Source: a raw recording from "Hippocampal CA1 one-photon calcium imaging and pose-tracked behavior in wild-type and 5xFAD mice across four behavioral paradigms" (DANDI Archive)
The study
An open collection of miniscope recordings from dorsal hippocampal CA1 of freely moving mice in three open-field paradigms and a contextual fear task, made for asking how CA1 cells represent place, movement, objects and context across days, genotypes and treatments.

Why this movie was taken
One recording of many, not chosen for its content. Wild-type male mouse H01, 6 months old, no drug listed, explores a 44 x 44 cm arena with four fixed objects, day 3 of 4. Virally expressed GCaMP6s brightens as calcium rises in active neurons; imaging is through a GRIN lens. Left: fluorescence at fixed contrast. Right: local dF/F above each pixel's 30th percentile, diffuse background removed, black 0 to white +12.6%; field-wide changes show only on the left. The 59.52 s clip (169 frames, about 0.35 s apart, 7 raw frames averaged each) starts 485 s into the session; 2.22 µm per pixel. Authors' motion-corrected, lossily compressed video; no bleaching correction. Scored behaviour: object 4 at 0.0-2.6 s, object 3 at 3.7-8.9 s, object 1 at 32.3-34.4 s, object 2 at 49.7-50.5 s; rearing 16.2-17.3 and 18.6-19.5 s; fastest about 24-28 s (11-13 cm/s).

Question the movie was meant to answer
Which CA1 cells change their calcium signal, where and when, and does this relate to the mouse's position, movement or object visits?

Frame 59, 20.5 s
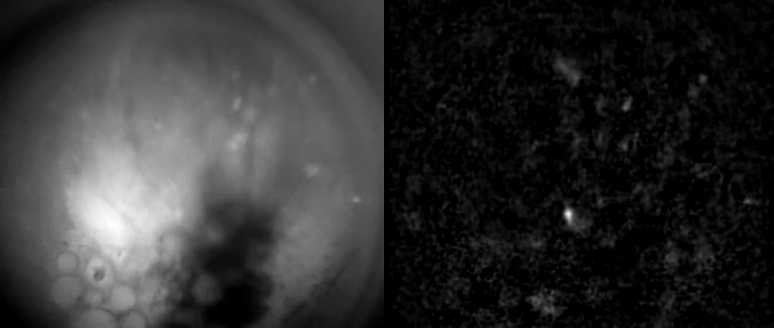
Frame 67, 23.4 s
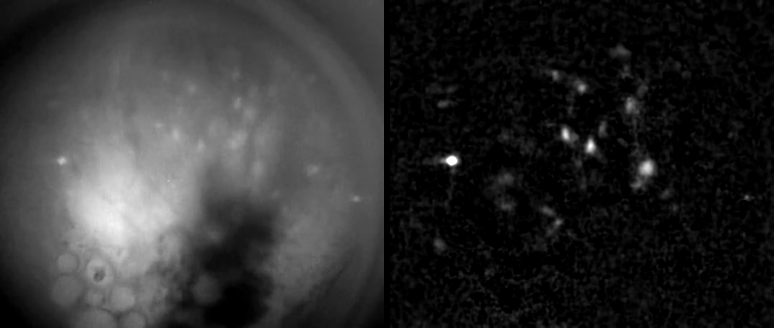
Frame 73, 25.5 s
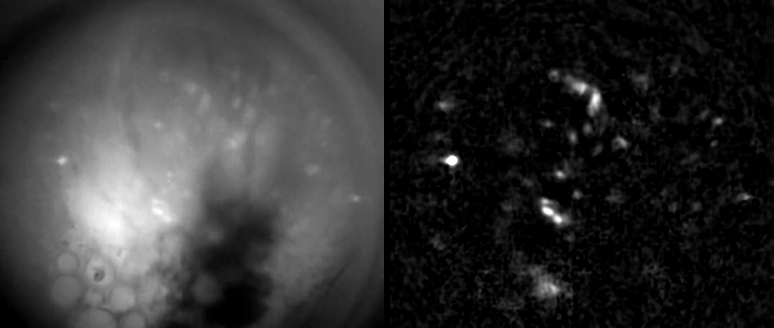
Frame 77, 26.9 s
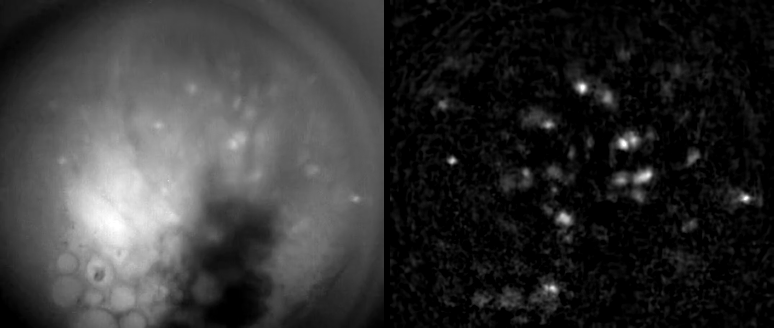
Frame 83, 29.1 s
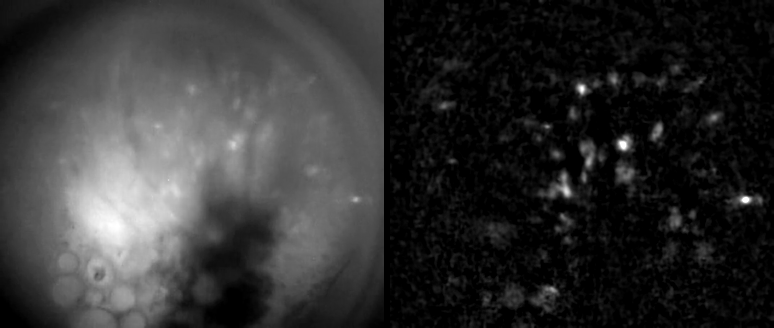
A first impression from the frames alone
One upper-right cell may stay on during slow epochs, including population lulls. Seen: a small source is visible at 17.0, 18.4 and 20.5 s while nearly everything else is dark. A source at the matching place is faint at 40.0-40.7 s, during another lull, and clear from 52.4 to 56.0 s, weakening by 59.5 s. It is not obvious in the fast-running sheets (25.5-28.7 s). The notes mention the 17-20 s and late episodes separately but do not link them. Known: some hippocampal cells fire preferentially at immobility or low speed. Inference: this could be a quiet-state pyramidal cell or an interneuron with inverse speed tuning. Against it: the mouse was moving at about 7 cm/s near 51-52 s, the signal in the 40 s lull is close to noise, and the 7.8 s lull shows no clear match. Place tuning, or two neighbouring cells, would also fit.

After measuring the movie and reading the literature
Edge cell shows no repeatable slow-movement preference
One small hippocampal cell at the edge of the view brightened in two slow spells, but it was dark in other slow spells, began to brighten during the fastest run, and in the same mouse two days earlier the cell at that place was dark in every slowest interval, so a slow-movement preference is not supported.

The decisive test, activity against speed and position together over the full session, cannot be run: there are no coordinates and only one minute of trace. The shorter tests that could be run did not support a slow preference.

What is seen: a real, cell-sized calcium source near the upper-right rim. It is present in unprocessed fluorescence (r = 0.97 with the processed panel; shifts <= 0.15 px), and its early and late bouts share a footprint (0.91). Linking them was right, although cells stacked in depth cannot be excluded.

On day 3 the source was active in 6 of 8 bins at <=2 cm/s, but also in 4 of 6 bins at >=6 cm/s and 8 of 16 between. The slow bins form five spells; it was active in two, silent in two and mixed with a neighbour in one. It began to rise at about 26.4 s, in the 13 cm/s bin. Correlation with speed is -0.32 (shift p 0.067), falling to -0.10 after decay correction, -0.16 without the time trend and -0.10 if calcium lags by 2 s. Six of 97 sources pass the same shift test, as chance predicts. Others reach +0.69 and -0.54, so the measure can find relations.

In the one other movie opened, the same mouse on day 1, the only source within 16 px of the expected place lies 0.5 px from it, with aligned footprint correlation 0.96. It was active in 0 of 8 slowest bins (rho +0.38), and both days pooled give 0.01. This is not positive tuning either: one bout dominates, and it was weak in other fast bins. Speed correlations were poorly reproducible across days for matched sources in general (0.22, n = 31).

Against my reading: after 16 s rho is -0.44 (p 0.09), 4th of 97; rho is -0.41 if activity leads speed; and the source ranks 1st of 97 in population lulls. That last result was selected by eye, has p 0.07, and becomes rank 80 of 100 with opposite sign on day 1.

Could processing produce it? Seven-frame averaging, the 30th-percentile baseline and background subtraction cannot explain the source, which is in the left panel. A one-minute excerpt with 2 s speeds and a few long bouts can easily produce the correlation.

Untested: cause. Place, rearing or corner, and epoch all fit; a whole-centre code does not (0.1 against 8.7 units). Negative-speed cells are already described (PMC6989659), so nothing new remains. The claim covers one source in one mouse.

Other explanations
1. Low-speed or quiet-state cell, about 8%. For: -0.44 after 16 s; largest bout at 2 cm/s; 6 of 8 slowest day-3 bins. Against: silent at 6-10 and 14-16 s; onset in the fastest run; 0 of 8 slowest bins on day 1; pooled rho 0.01.
2. Cell active in population lulls irrespective of speed, about 8%. For: rank 1 of 97 on day 3. Against: it was picked for that look; shift p 0.07; on day 1 rank 80 of 100 with opposite sign, p 0.78.
3. Restricted place field, within the leading explanation. Not testable: no xy coordinates. Activity over the whole centre zone is not the code: 0.1 units at 3.3-12.1 s, 8.7 at 51-59.5 s.
4. Rearing or corner, within the leading explanation. For: the 16 s onset. Against: decline during the 21.4-23.7 s corner stay, largest bout without rearing, no rise in the day-1 corner stay at 37.9-43.4 s. Which corner is unknown.
5. Two neighbouring cells. Not supported for the two main bouts (0.91); partly true at 33-35, 37-38.7 and 39.5-41.5 s (0.20, 0.71, 0.62). Two cells stacked in depth cannot be excluded in one-photon images.
6. Motion, display or excerpting. Motion and display do not explain the source. Excerpting to one minute can explain the speed relation.
7. Interneuron versus pyramidal identity: untestable; CAG promoter.

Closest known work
Nearest, PMC6989659 (opened by passages): rat open-field units in CA1, CA3 and entorhinal cortex; defines negative-speed principal cells and interneurons against shuffles, with the lowest proportion of negative-speed principal cells in CA1. Same: the proposed cell class. Differs: spikes, rats, shuffle-tested. Nothing new is left here, because our source fails the shuffle.
PMC13400744 (opened by passages): mouse CA1 place cells keep coding place in awake immobility; about half raise in-field firing in active immobility. Differs: head-fixed, electrophysiology, true immobility.
PMC8432898 (opened by passages): miniscope, septum with CA1 and CA3 comparison; speed modulation by mutual information; septal velocity tuning not significantly stable over time. Differs: mainly septum.
PMC6428725 (opened by passages): CA1 interneuron calcium in running and immobility; head-fixed, dendrites.
PMC8775446 (opened by passages): CA1 miniscope in free exploration; the passages found give no inverse-speed cell.
PMC11501041, PMC9209472 (not opened, abstracts only): CA1 interneurons in immobility; GABAergic CA1 stability.

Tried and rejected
Not possible here: regression on position (no xy), full-session trace, frame-resolution speed (only 2 s means), days 2 and 4.
Not used as evidence: per-frame correlation with speed (p about 1e-5), because it ignores slow calcium decay and 2 s speed bins. NMF of the local patch gave one component at the source with the same time course. Decay constants 0.8, 1.5 and 3 s gave rho -0.13, -0.09 and +0.04. Speed correlations of 31 position-matched sources were weakly reproducible across days (rho 0.22, p 0.23; about 5 matches expected by chance), so a reversal by day is common and does not on its own disprove tuning. My first draft misread three bin values (day 1 at 22-26 s, day 3 at 36-52 s, and the lull rank); they are corrected here from checks.

